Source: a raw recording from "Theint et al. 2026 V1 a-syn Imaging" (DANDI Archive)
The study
The authors inject primary visual cortex (V1) of Thy1-jRGECO1a mice with alpha-synuclein pre-formed fibrils, which seed aggregates like those of Lewy body dementias, or with a control solution. They image the awake mice through a cranial window over the following months.

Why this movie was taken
It is one of many recordings of spontaneous and visually evoked activity, not chosen for what it shows. Mouse 329, awake and head-fixed, faces a black screen 5 months after injection; the file does not say which injection it got. Two-photon imaging, upper layers of V1, 36 µm deep. jRGECO1a brightens in neurons and their processes when they fire; it does not report aggregates. Left: fluorescence, fixed contrast. Right: same field, dF/F above each pixel's 30th percentile in the clip, 0% black to +60% white; faint flickering grain is photon noise. Raw rate 10 Hz, 4 frames averaged, so 0.4 s per frame; 150 frames, 0 to 59.6 s, an excerpt (raw frames 2211-2810 of 3000). Pixels 1.1 µm. Rigidly aligned in plane, smoothed, edges trimmed; motion in depth remains and bleaching is uncorrected. No stimulus events are listed. The picture may be rotated or mirrored.

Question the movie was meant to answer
What spontaneous neuronal activity, if any, occurs in this V1 field without a visual stimulus, and how does such activity compare between fibril-injected and control mice?

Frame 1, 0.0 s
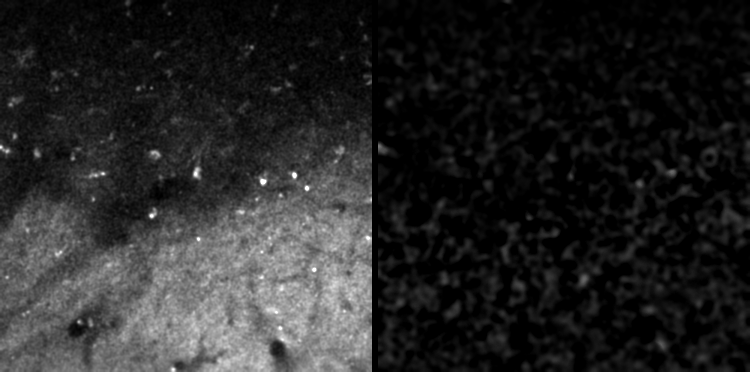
This plane, 36 µm down in V1, probably cuts mostly through layer 1, where pyramidal neurons from deeper layers spread their apical tuft dendrites among incoming long-range and local axons. Thy1 drives jRGECO1a mainly in those pyramidal cells; when they fire or their dendrites spike, calcium enters and the indicator brightens. In Thy1-jRGECO1a visual cortex the signal then halves in only 0.11-0.18 s (PMC6181368), so a brief burst should mostly clear within one 0.4 s frame, and a longer lift needs continued input or a change of focus. Here the finely textured, bright tissue is labelled neuropil, with no clear cell bodies, and the dark gaps and branching tracks through it are probably blood vessels, whose contents lack indicator. The dim region beyond the oblique border probably lies in the meninges or at the pial surface, cut because the cortex tilts or curves. Its scattered bright spots could be autofluorescent cells or debris. The compact puncta within neuropil could be processes in cross-section or unresponsive indicator trapped in lysosomes, which jRGECO1a is known to form (PMC4846379); brightness alone cannot identify them as active, or as synuclein aggregates.

With only a black screen, the mouse's activity should come from internal drive such as arousal and movement, which fibril seeding might alter. At this moment the neuropil is near its resting calcium level: dF/F shows mostly photon noise and a few faint spots, one of them in the neuropil at the end of a thin dark profile, with no coordinated rise.

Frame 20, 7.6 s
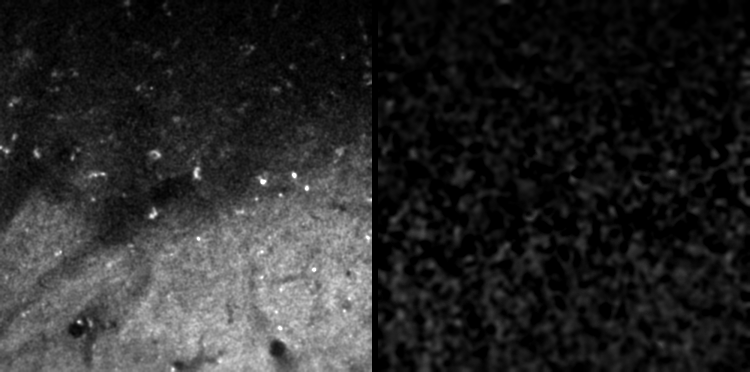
The labelled dendrites and axons stay close to resting calcium for most of these 7.6 s, with one small, broad lift. The neuropil climbs over three frames to about 5% above rest at 3.6 s and is near rest by 5.2 s, while the tissue just beyond the border does not brighten. Shared input to many tufts could do this, and because jRGECO1a clears quickly, a swell this slow would need input that built up and continued for about a second.

Movement in depth is at least as likely. The fine structure of the field changes around 3.2 s, and compact spots along the cortical border brighten at the same time, then come and go at the same sites until about 6.8 s. They coincide with puncta that are bright throughout, so they are more likely stable objects shifting slightly through focus than boutons or dendrites firing repeatedly.

This quiet probably reflects sparse or unsynchronised drive to layer 1 without a visual stimulus. Summed neuropil can hide single-process activity, so it does not show that the neurons are silent, nor does it point to fibril or control injection.

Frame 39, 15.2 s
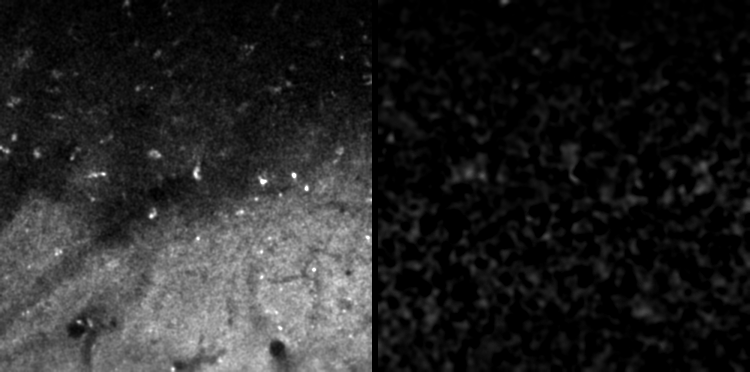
The layer 1 neuropil rises together at 8.0 s, the clearest field-wide event so far, then rests through 15.2 s. It goes from rest at 7.2 s to about 7% above it at 8.0 s and is back by 8.8 s, on both sides of the oblique vascular track; the tissue beyond the border gains roughly half that fraction. Many tuft dendrites and axons gaining calcium together for about half a second would look like this, and the fast return suits jRGECO1a. The fine structure of vessels and puncta does not change detectably, and bright objects beyond the border do not brighten with it, so neither an obvious depth shift nor a flicker in light explains it well. Arousal or movement could be the drive, but behaviour is not shown.

A small spot stands out from this lift at 8.0 and 8.4 s, at the end of the thin dark profile where a faint spot sat at 0.0 s. A dendrite, a group of boutons or a small cell there could have fired briefly.

The faint patches at 15.2 s lie mostly along the cortical border and around objects in the dim region that were bright already. Tissue there changes steeply with depth, so a small movement of the brain explains them better than firing.

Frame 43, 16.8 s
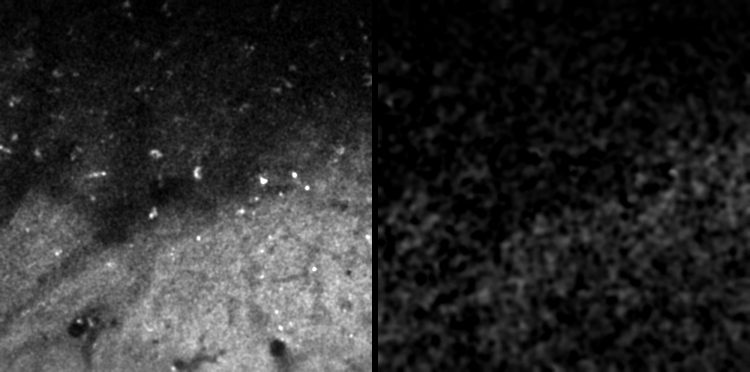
The layer 1 neuropil brightens almost everywhere at once at 16.8 s, a second field-wide lift, slightly smaller than the one at 8.0 s. It stood a little below rest at 16.4 s, so the rise takes no more than one 0.4 s frame and shows no visible spread from a starting point. The lift reaches only about 5% above rest. It follows the labelled tissue on both sides of the oblique vascular track and is weaker in the dim region beyond the border, though the dF/F map damps dim tissue and exaggerates that difference.

That pattern fits many tuft dendrites and axons gaining calcium together. With no listed stimulus, the drive could be a change in arousal or movement; in other awake mice, locomotion raises calcium in layer 5 tufts in V1 (PMC6974354), but behaviour is not shown here.

Movement in depth is a strong rival, stronger than at 8.0 s. The fine structure of the field changes between 16.0 and 16.8 s, just as the neuropil rises, and the brief dip at 16.4 s is shared by the tissue beyond the border. A calcium rise and a shift of the imaged plane may both be present.

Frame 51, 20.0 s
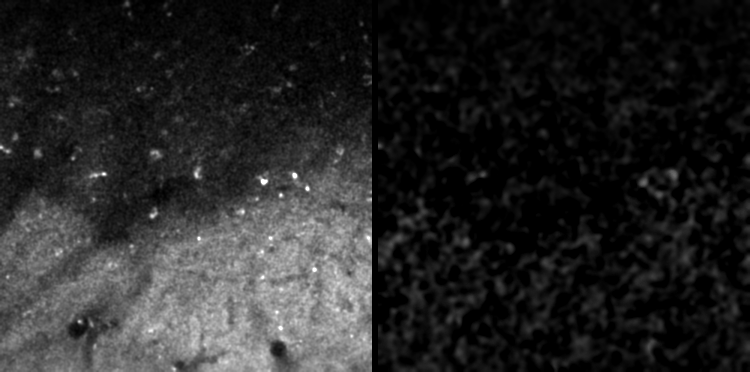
The layer 1 neuropil waxes, wanes and returns toward resting calcium by 20.0 s. After 16.8 s the lift fades almost to rest at 17.6 s, then builds again to its highest point, about 7% above rest, at 18.8 s and ebbs over the next second. jRGECO1a in these mice clears in a fraction of a second, so the first fade suits a short shared burst, while the slow second swell would need input to the tufts and axons that lasted a second or two, as a brief arousal change might provide.

The second swell, however, comes with a real shift in depth. At 18.0 s a crescent-shaped object beyond the border abruptly dims while compact puncta along the border and the elongated structure outside the neuropil brighten, and all hold their new levels through 20.0 s. Vessels and stationary objects cannot change like that by firing, so a different plane is being cut, perhaps because the mouse moved. A slightly deeper cut through sloping cortex would also brighten the neuropil. The swell therefore cannot be credited to calcium with any confidence, even though it fades while the new plane is still in view, which leaves some room for it.

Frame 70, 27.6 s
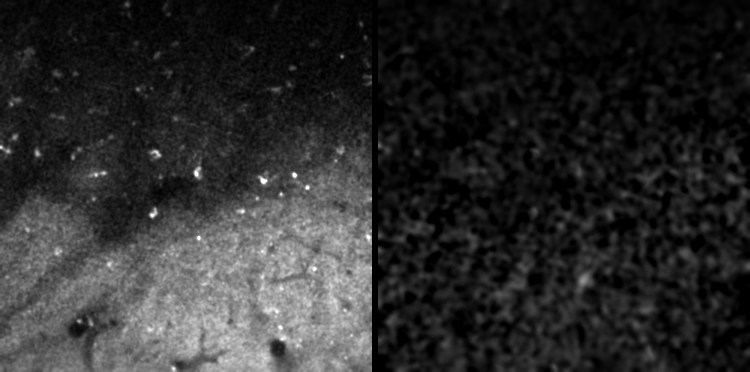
The layer 1 neuropil first settles below its usual resting level, then shows weak, intermittent lifts. Tuft dendrites and axons are quiet at 20.8-22.8 s, raised by about 4% at 24.0 s, low again at 24.8 s, and broadly raised at 26.4 and 27.6 s, when the lift reaches about 5%. Fluctuating shared input could produce this. The largest structural change so far, with vessels and puncta altering between 21.2 and 22.0 s, falls inside the quiet spell and leaves the neuropil low, so a depth shift does not by itself lift it; around 24 to 27.6 s the plane is comparatively steady. Against calcium, the tissue beyond the border gains nearly as large a fraction at 27.6 s, as broad haze or a small focus change would give.

The best local candidate is the spot at the end of the thin dark profile, the same site that flashed at 8.0 s. It brightens at 24.0 s, falls within one frame, is raised at 26.4-26.8 s and is strongest at 27.6 s, about a quarter brighter than its surroundings. Rise and loss within a frame suit jRGECO1a, so a small labelled structure there may be repeatedly gaining calcium. Moving into focus could do the same.

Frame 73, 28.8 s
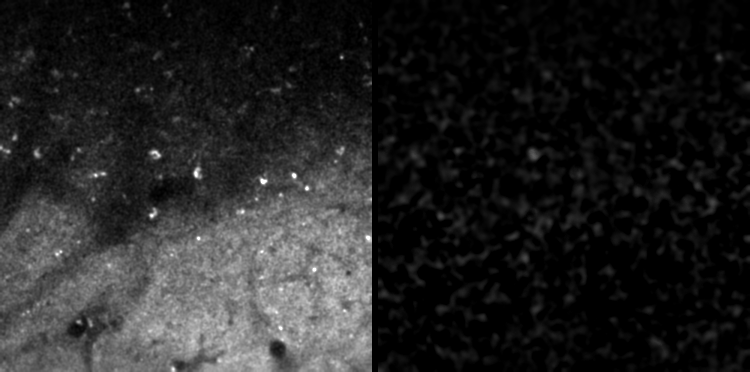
The layer 1 neuropil returns to resting calcium by 28.8 s: the faint broad lift is still present at 28.0 s, thinner at 28.4 s and gone at 28.8 s. The local spot fades with it, holding at 28.0 s, weaker at 28.4 s and barely above the grain at 28.8 s. It stays in one place, with no spread along a process. This fade takes about three frames, longer than jRGECO1a needs to clear a single brief burst in these mice, so if it is calcium, the firing probably tapered off rather than stopping at once.

Depth movement remains a rival, but the evidence for it here is weak. The vessels and puncta show no jump in sharpness beyond the grain, only a slow drift. A small movement could still carry a thin source partly out of focus. The spot left at 28.8 s sits on an object beyond the border that was bright throughout, so it is better explained by a stable object near focus than by firing.

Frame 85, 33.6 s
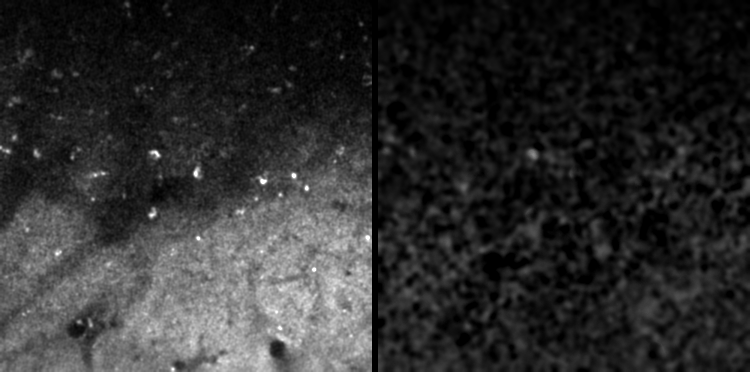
The layer 1 neuropil leaves its quiet level only in small, uneven lifts, then rises more broadly at 33.6 s to about 6% above rest. Between 29.2 and 32.4 s the lifts reach 3-4%, often strongest in the neuropil farthest from the oblique vascular track, with no consistent spread from one site to another. Tuft dendrites and axons could be receiving weak, fluctuating input. The spot at the end of the thin dark profile brightens once more at 29.2 s, then falls to or below its surroundings from 30.0 s.

The bright object beyond the border stays raised in dF/F throughout. A jRGECO1a transient would fade in a fraction of a second, so a lasting change in focus, which drifts around 28 to 30 s, explains this better than a single burst. The rise at 33.6 s comes without a detectable change in vessels or puncta, which favours shared calcium, but the dim region gains about the same fraction, so the rise is not clearly confined to labelled tissue. A soft patch in the neuropil at 33.6 s, barely hinted at 32.8 s, could be local dendritic or axonal calcium, but a single weak appearance cannot establish that.

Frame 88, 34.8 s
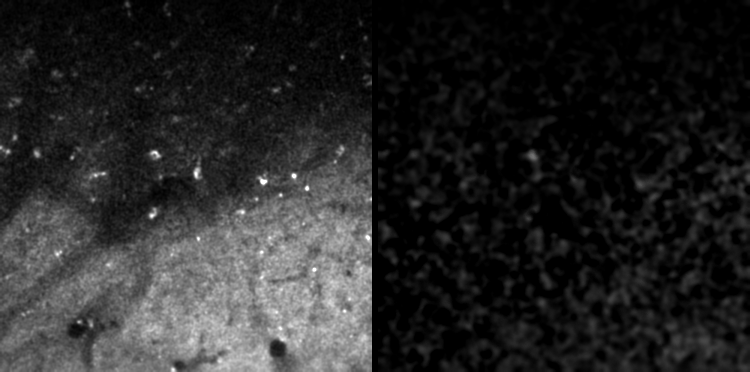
The layer 1 neuropil falls part of the way back by 34.8 s after a weak, uneven lift. At 34.0 s the lift is strongest where the neuropil meets the dim region, at the end of the border farthest from the oblique vascular track, while the opposite side has already faded. Tufts and axons on one side could share a brief input, but the cortical surface slopes out of the imaged plane along this edge, so a small movement in depth would brighten it too.

Two compact sites in the neuropil, nearly 80 µm apart, flash together at 34.4 s and are gone at 34.8 s. One is the site at the end of the thin dark profile seen at 8.0 and 27.6 s, already half raised at 34.0 s and about a third brighter than its surroundings at its peak; the other lies beside a punctum that stays bright. Loss within one 0.4 s frame is what jRGECO1a in these mice should show after a brief burst, and vessels and puncta do not change detectably. Two dendrites, axon groups or small cells sharing a short input fits well; a very small shared focus change remains possible. The soft patch of 33.6 s is gone, and the bright object beyond the border stays mildly raised.

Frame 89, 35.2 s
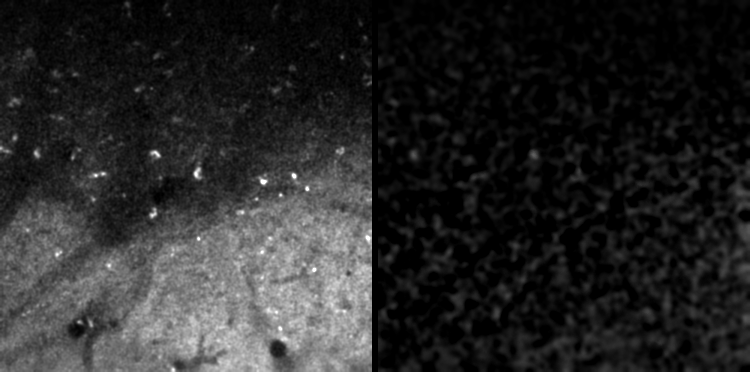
The layer 1 dendrites and axons stay close to resting calcium across this 0.4 s step, about 3% above their quiet level. The faint lift is mainly on the side farthest from the oblique vascular track and clearest in a patch at the edge of the field, where tufts and axons could be receiving weak input. Nothing spreads, and the two compact sites that flashed at 34.4 s do not stand out.

The brain holds its depth as far as the anatomy shows. The thin vessels, the branching vessel and the neuropil puncta differ between the two frames only by about as much as photon noise makes any pair of frames differ, so small apparent changes in their sharpness should not be read as movement. This steady plane is a useful baseline for judging whatever the neuropil does next.

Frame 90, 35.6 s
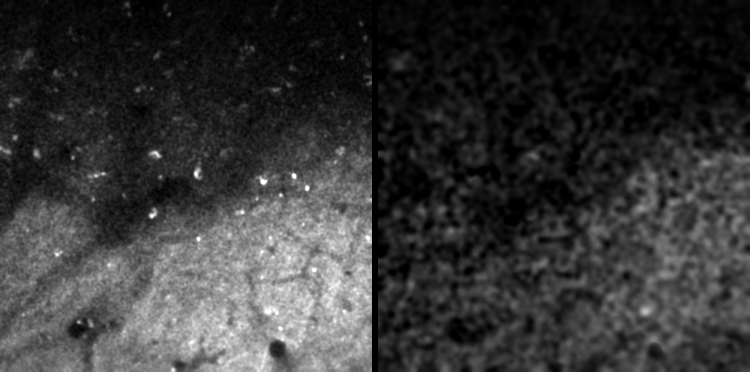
The layer 1 neuropil brightens broadly within one 0.4 s frame, the strongest rise yet: from about 3% to 14% above rest. On the side farthest from the oblique vascular track it reaches about 17%, roughly twice the level on the opposite side, while the tissue just beyond the border gains about half as much as the neuropil overall, as haze from labelled tissue out of focus would give. Many tuft dendrites and axons gaining calcium together would produce this, perhaps with arousal or movement, which are not recorded here.

Calcium is the better explanation this time. Vessels and puncta keep the sharpness they had at 35.2 s, and stable bright objects beyond the border stay about as bright as before, so neither a shift in depth nor a change in light accounts for a rise this large and this uneven. A small movement below what the anatomy can show cannot be excluded.

The strongest local spot is one of the two sites that flashed at 34.4 s, beside a punctum that stays bright. It is now a diffuse patch about the size of a small cell body, rising above the general lift, so part of a cell or a cluster of processes may be firing with it.

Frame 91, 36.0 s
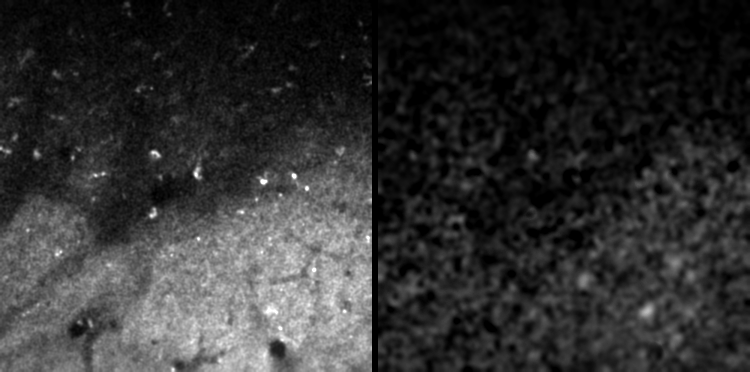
The layer 1 neuropil loses about a third of its broad lift within 0.4 s but stays about 10% above rest, still strongest on the side farthest from the oblique vascular track. jRGECO1a in these mice would clear a single brief burst almost entirely in this time, so dendrites and axons are probably still receiving input, only less of it. The vessels and puncta hold their sharpness, within the grain, so a second depth shift is not needed to explain the partial fade.

The strongest local patch persists beside its constant punctum, now about 30% brighter than its surroundings. Two softer patches also stand out in the neuropil. One is the site at the end of the thin dark profile, where a short bright arc lies against a small dark hollow; it is rising again, as at 8.0, 27.6 and 34.4 s. Both recurring sites brighten as the shared lift wanes, so they could belong to small cells or processes that go on firing after the rest of the neuropil begins to settle.

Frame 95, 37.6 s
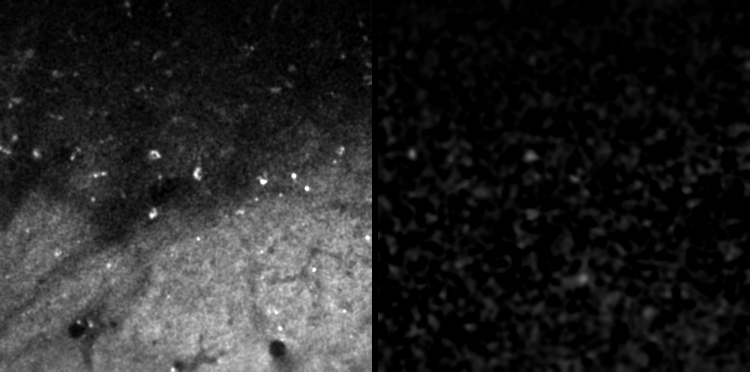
The layer 1 neuropil stays 7-8% above rest through 37.2 s, then drops almost to resting calcium within one frame at 37.6 s. With an indicator that halves in under 0.2 s, a lift held for two seconds means that tufts and axons kept receiving input, and a sudden end to that input would give just this one-frame fall. Its distribution also changes: by 37.2 s the side nearer the oblique vascular track is the more raised, so the shared drive probably shifted between groups of processes. Vessels and puncta do not change detectably at the drop. The tissue beyond the border falls too, though less, so a small focus contribution remains possible.

The site at the end of the thin dark profile is now the best candidate for local activity. It stays 25-35% brighter than its surroundings from 36.4 s, and holds at 37.6 s when the neuropil has already fallen, so it is not simply following the shared lift. It looks like an arc about 13 µm long around a dark hollow, which could be the rim of a small labelled cell body or a curved process. The patch beside the constant punctum also persists, more weakly. A faint thin streak at 37.2 s may be a connected process, but appears only once. The other soft patch is gone by 36.4 s.

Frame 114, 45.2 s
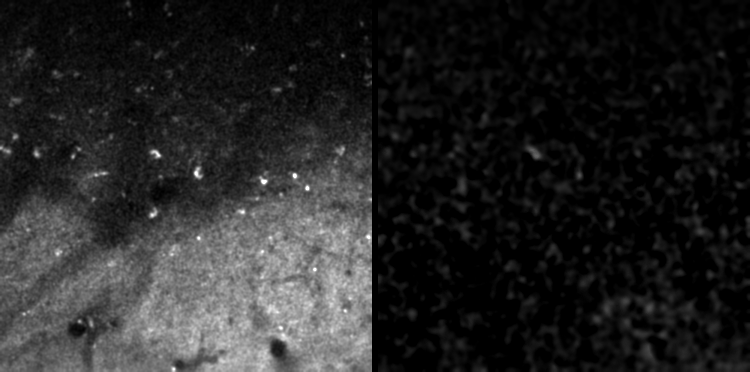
One small site in the layer 1 neuropil probably keeps taking up calcium, while the surrounding dendrites and axons rise weakly and return to rest. The spot at the end of the thin dark profile stays raised after 37.6 s, jumps at 38.8 s to its brightest yet, over 40% above its surroundings, and sinks through 40.8 s. It is still faintly present at 41.6 s, brightens again by 44.8 s and is lost within one frame at 45.2 s. The quick jump and loss suit jRGECO1a and come without a change in vessels or puncta, so brief bursts in one dendrite, bouton group or small cell fit them. The slow sink lasts far longer than the indicator does, so it means either tapering firing or gradual drift through focus.

The neuropil lifts broadly but weakly, by no more than 4%, at 38.8, 40.0 and 40.8 s, then stays near resting calcium apart from a slight lift at 42.4 s. At 45.2 s a faint patch appears near the round, probably vascular profile, around the second recurring site. Local input to tufts could start this way, but so could a small focus change beside a vessel.

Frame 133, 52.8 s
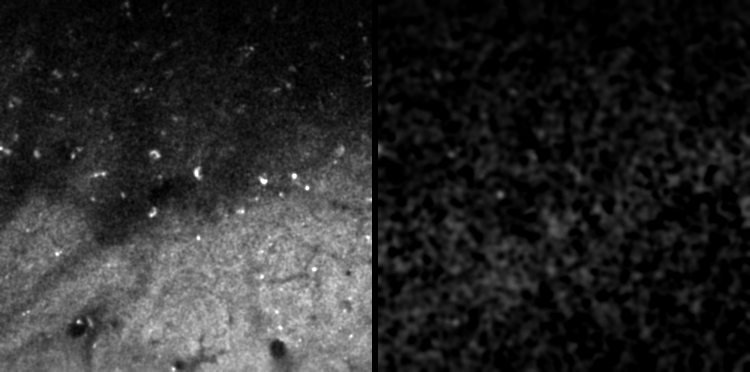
The layer 1 dendrites and axons sink to their quietest level at 48.8 s and stay low until a weak lift at 52.8 s, but two small sites stay active through the first part of this lull. The faint patch near the round vascular profile condenses by 46.0 s onto the site beside the constant punctum and holds there, about a quarter above its surroundings, until 47.6 s, then falls. The site at the end of the thin dark profile is raised over the same two seconds, strongest at 46.8 s, and fades by 48.8 s. Shared input to both could do this, while a plane that happens to suit both would look similar. At 52.4 s the second site flashes again for one frame, with a weaker rise at the first, and is mostly gone by 52.8 s, as a brief burst reported by jRGECO1a should be.

The later neuropil lift has a new distribution. Around 50.4 s only the border is slightly raised while the neuropil deepest inside it stays low; by 52.8 s the lift is strongest on the side of the oblique vascular track. Changing input could favour different tufts, but vessels and puncta do change around 51.6 s, so the brain probably moved slightly in depth, and that explains much of this weak lift at least as well as shared firing.

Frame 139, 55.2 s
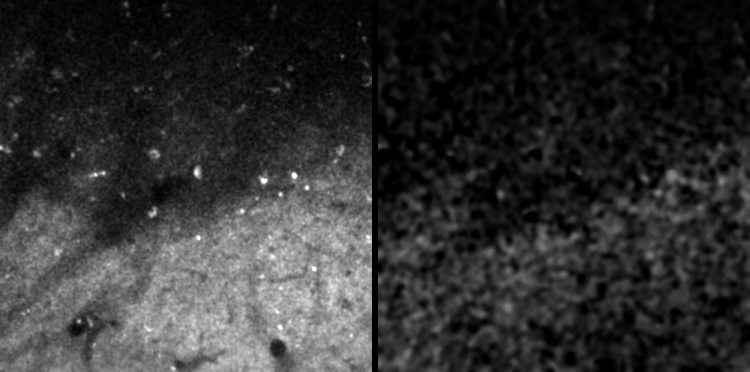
The layer 1 neuropil drops back to resting calcium, stays quiet for over a second, then brightens broadly by 55.2 s. The 52.8 s lift is gone within one 0.4 s frame; a brief shared burst would clear that fast with this indicator, but the plane also changes a little around then, so the drop settles nothing. The neuropil deepest inside the border is quietest at 54.0 and 54.4 s. The new lift begins at 54.8 s as a band along the border, then covers most of the neuropil at 55.2 s, about 9% above rest and strongest toward the oblique vascular track. Shared input to tuft dendrites and axons, perhaps with arousal or movement, could produce such a rise.

The brain clearly moves in depth at the same step, however, the most definite shift since about 22 s: vessels and puncta change together, a compact punctum on the border brightens abruptly, and rounded objects beyond the border begin to dim. A start along the border is also what a deeper plane through sloping cortex would give. In other awake mice the imaged plane moves by several microns and shifts during running (PMC7318612). Movement probably contributes much of this rise, with calcium possibly added.

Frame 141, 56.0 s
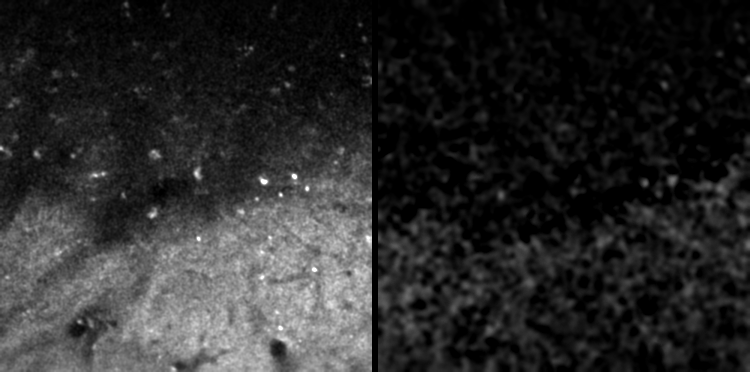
The layer 1 neuropil gives up roughly a quarter of its rise in one frame and then holds: it is still 5-6% above rest at both 55.6 and 56.0 s. The side toward the oblique vascular track stays the most raised, while the tissue at the border itself loses most of its lift. Tufts clearing calcium after a brief shared input would fall further than this, since jRGECO1a in these mice clears in a fraction of a second, so the part that remains needs either continued input or a changed plane.

A changed plane is the safer explanation. The tissue just beyond the border, which has little labelled neuropil, returns to its earlier level while the neuropil stays up, and the crescent-shaped object there stays dimmer than before the shift. The same combination of a dim crescent and raised neuropil appeared around 18 to 20 s, which suggests the brain has moved to a similar depth.

The compact spots at the border sit on puncta that were bright throughout, so they more likely shifted in focus, against a darker surround, than fired.

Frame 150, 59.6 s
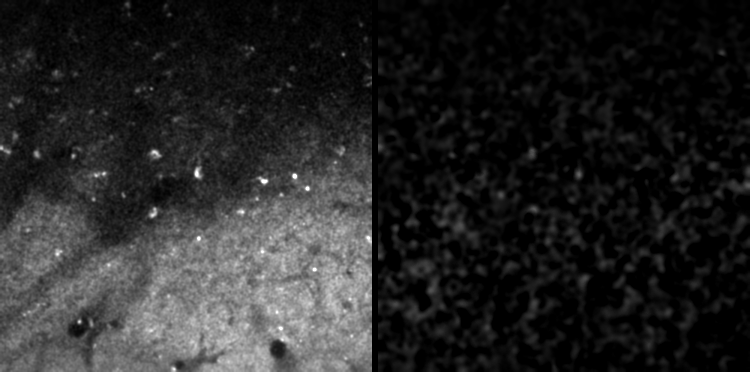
The layer 1 neuropil stays 4-5% above rest until 58.4 s, then settles close to resting calcium by 59.6 s. Continued weak input to tufts and axons could hold it up, but the brain is still in its shifted plane for all of this time: the tissue beyond the border is darkest, the crescent-shaped object is dim, and long-bright puncta stand out. At 58.8 s those objects recover within one frame and the neuropil begins to fall, so most of this plateau probably came from depth. The last step down, between 59.2 and 59.6 s, follows after the plane has largely returned and may include some calcium clearing. The site at the end of the thin dark profile was dim throughout the shift and reappears as the plane returns, so its slow changes depend on focus even if its one-frame flashes do not.

Over this minute, two broad lifts stand apart from detectable movement: the short one at 8.0 s and the larger one from 35.6 to 37.2 s, which is the best candidate for shared activity. The two recurring sites are the best candidates for local firing. None of this identifies the injection.

